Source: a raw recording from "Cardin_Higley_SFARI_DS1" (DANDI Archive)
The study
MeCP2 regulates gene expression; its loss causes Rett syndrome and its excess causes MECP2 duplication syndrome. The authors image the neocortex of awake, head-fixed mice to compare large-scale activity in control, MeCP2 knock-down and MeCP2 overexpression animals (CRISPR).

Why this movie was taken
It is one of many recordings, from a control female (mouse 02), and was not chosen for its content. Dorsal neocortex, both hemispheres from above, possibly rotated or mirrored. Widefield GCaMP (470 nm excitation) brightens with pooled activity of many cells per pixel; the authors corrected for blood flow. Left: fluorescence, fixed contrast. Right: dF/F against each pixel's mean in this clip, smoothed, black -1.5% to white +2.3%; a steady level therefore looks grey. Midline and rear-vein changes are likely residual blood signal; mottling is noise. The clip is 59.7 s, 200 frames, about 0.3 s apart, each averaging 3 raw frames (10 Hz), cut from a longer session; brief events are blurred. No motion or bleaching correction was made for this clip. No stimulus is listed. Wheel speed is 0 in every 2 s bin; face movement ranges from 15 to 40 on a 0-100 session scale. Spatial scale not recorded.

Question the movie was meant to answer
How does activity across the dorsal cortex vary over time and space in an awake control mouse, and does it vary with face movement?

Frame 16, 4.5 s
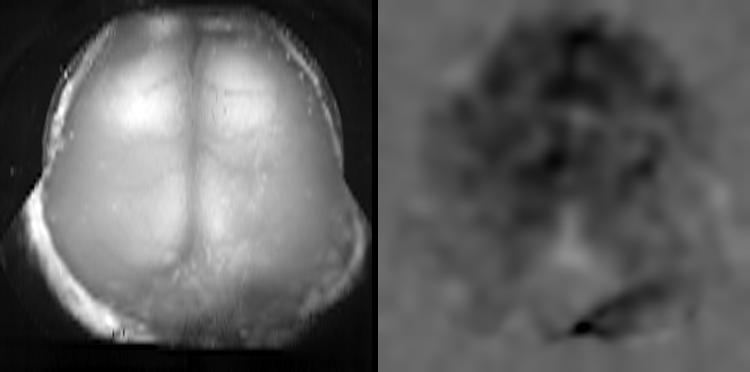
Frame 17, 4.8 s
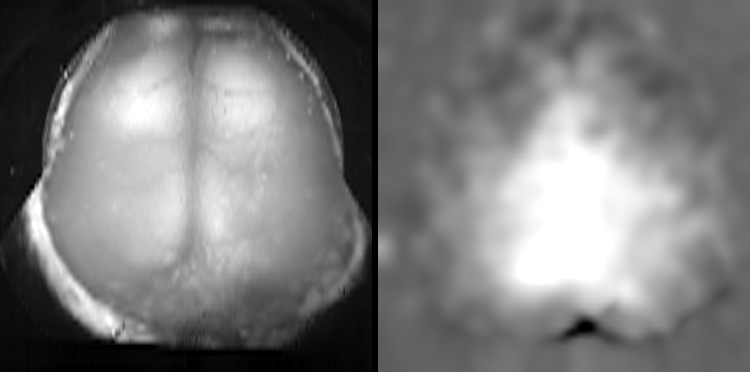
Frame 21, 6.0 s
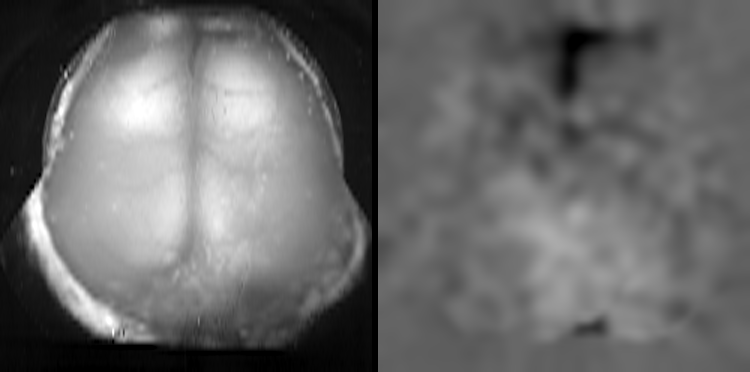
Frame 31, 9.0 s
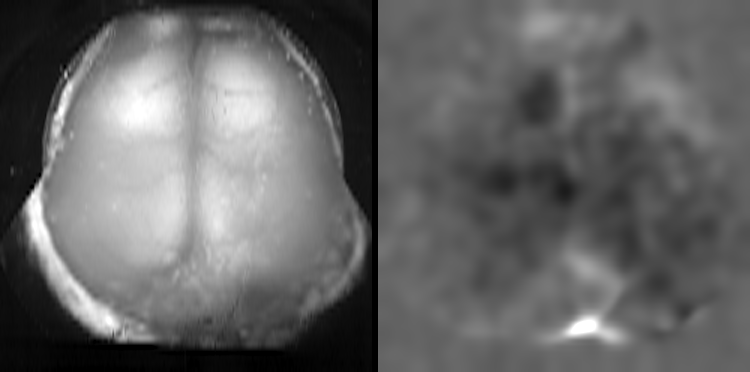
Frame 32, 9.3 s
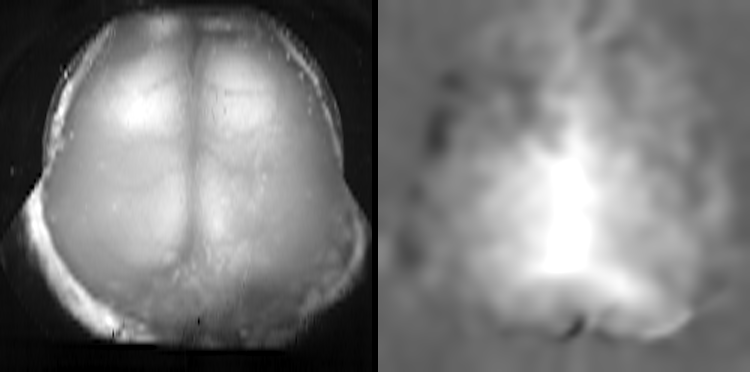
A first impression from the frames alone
Posterior activations recur about every 4 s for most of the clip, then the rhythm lapses as face movement falls. The posterior rises in the notes fall at about 0.6, 4.8, 9.3, 12.9, 16.2 (weak), 21.0, 25.2, 28.8 (smaller), 32.7, 37.8 and 42.0 s. The ten intervals run from 3.3 to 5.1 s, with a mean of about 4.1 s. The sheets confirm the strong members at 4.8, 9.3, 21.0, 25.2 and 42.3 s. After about 48 s the cadence lapses, and face movement is low until the last burst. The notes describe recurrence but not this spacing. Inference: a slow (about 0.25 Hz) arousal or facial-movement rhythm could pace posterior cortex. A repeated event absent from the background, such as sound, light or reward, could also do so. Caution: the series was picked by eye, includes weak rises and omits extra rises at 2.1 and 39.0 s, so the regularity may be partly selection.

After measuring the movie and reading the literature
Cortex flashes with face movement, briefly 4-second spaced
In one still, awake mouse the cortex brightened in short bursts, strongest toward the rear, that mostly coincided with small face movements and for about half a minute came roughly every four seconds before becoming uneven.

What could not be tested comes first. Whether this mouse has a 4 s rhythm needs the whole session and a face trace at frame rate; I had 60 s and 2 s face averages. A free search of the spectrum found no significant peak, and none of the five other movies, including another from the same mouse, shows the spacing.

The events themselves are real. All 11 listed rises are present on both sides, off the midline veins, and mostly last about a second. They are strongest over medial posterior cortex, but anterior cortex rises with them at about half the size. Image motion and repeated frames do not explain them.

The timing is half right. In the first 34 s a fixed detection rule finds nine events averaging 4.0 s apart. Allowing for the choice of window, the autocorrelation gives p=0.03; power around 0.25 Hz gives p=0.02. At strict thresholds the regularity disappears. Face movement alternates over the same period, which shows that the reader did not invent the pattern, but events that merely cannot recur within 3 s would often do the same (p=0.16). The claimed ending is wrong: even spacing stops when face movement becomes higher and sustained, about 34 s, not when it falls at about 50 s.

The firmer result is that cortical bursts and face movement go together in this clip: r=0.81 over 30 bins, exceeded by none of 29 shifts; 12 of 15 detected events fall in high-movement bins against 3 of 15 event-free bins. This holds where the spacing is uneven. Three of 15 events, including the weak one at 16.2 s, are exceptions. Away from running, the coupling recurs in 3 of 5 other movies, but not in the same mouse's other clip or clearly in the overexpression mouse, so I do not generalise it.

I read these as cortical activity accompanying brief movements. That they are twitches, that arousal drives them, and whether cortex or face leads are untested. The nearest paper reports spontaneous face twitches with phasic cortical acetylcholine, fluctuating at 0.1-1 Hz; related work links twitches to pupil and auditory cortex and fidgets to visual cortex. What remains new is one short, loosely regular run in one clip.

Aliased heartbeat and an unlisted jittered stimulus are unlikely but untested. Short excerpting and 2 s binning could both exaggerate the rhythm. The record is silent and no source paper was found.

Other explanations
1. Genuine ~0.25 Hz behavioural or arousal rhythm, about 14%. For: CV 0.14 over 8 intervals, scanned autocorrelation p=0.03, band power p=0.02, face alternation. Against: 0 of 5 other movies, threshold dependence, no peak after free frequency search, and a 3 s refractory time alone reproduces the face alternation (p=0.16). Face alternation is recorded separately but is coupled to the events, so it rules out selection by eye, not chance.
2. Unlisted stimulus (sound, light, reward), about 8%. For: sharp onsets; sounds can evoke near-identical twitches (PMC13326863). Against: straight-line clock leaves 0.42 s residual SD and the run stops. A jittered stimulus cannot be tested here.
3. Heartbeat near 10 Hz aliased at 10 Hz sampling, or residual blood signal, about 6%. Against: narrow skewed pulses (derivative skew 1.5), fast onset, broad parenchymal map, face coupling. No haemodynamic channel or heart rate was available to test it.
4. Head motion or illumination: motion shifts at most 0.04 px; background fluctuation within about 0.1% dF/F, though weakly correlated with the trace (r 0.16).
5. Selection by eye: partly true (2.1, 34.5 and 39.0 s omitted).

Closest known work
Nearest: PMC13251989 (opened at passages): pupil, facial movement and cortical acetylcholine in awake head-fixed mice fluctuate spontaneously at 0.1-1 Hz, mostly as brief face twitches with phasic ACh. Same: brief face events recurring every few seconds with a cortical signal. Differs: fibre photometry of ACh, no cortex-wide calcium map, no regular spacing in the passages read. Left as new: only a single-clip example of posterior-weighted calcium pulses with a short loosely regular run.
PMC13326863 (passages): brief whisking outside locomotion is part of a whole-body twitch, followed by pupil dilation; tones evoke near-identical movements. Differs: auditory cortex.
PMC9512619 (passages): fidgets recruit 47% of neurons across visual areas and layers. Differs: two-photon, visual cortex.
PMC11136495 (passages): neurons across cortex follow whisk and walk bouts. Differs: cellular, not pulse timing.
PMC10238096 (passages): cholinergic and noradrenergic axons coherent with facial movement at low frequency. Differs: axons.
PMC5105162 (passages): noradrenergic activity coherent with pupil at 0.03-0.4 Hz. Differs: axons and pupil.

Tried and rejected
Motion and duplicated frames do not account for the events. Free-frequency spectrum, longest alternating face run (p=0.48) and whole-clip face alternation (p=0.14) were not significant. Poisson-with-refractory comparison on eight pre-chosen intervals (p 0.00001-0.009) ignores selection and was not relied on. My earlier statement that coupling is general to all movies was narrowed: in still bins it holds in 3 of 5 others. Averaging and excerpting: 3-frame averaging cannot create multi-second spacing from real sub-second events, but limits event times to 0.3 s and does not remove an alias already present at 10 Hz. A 4 s cycle is at the limit of 2 s face bins, so bin placement can exaggerate or hide alternation. A 60 s excerpt with a window picked afterwards can make a chance run look like a rhythm. dF/F against the clip mean sets the baseline but not pulse times. The aliasing literature search was not possible.

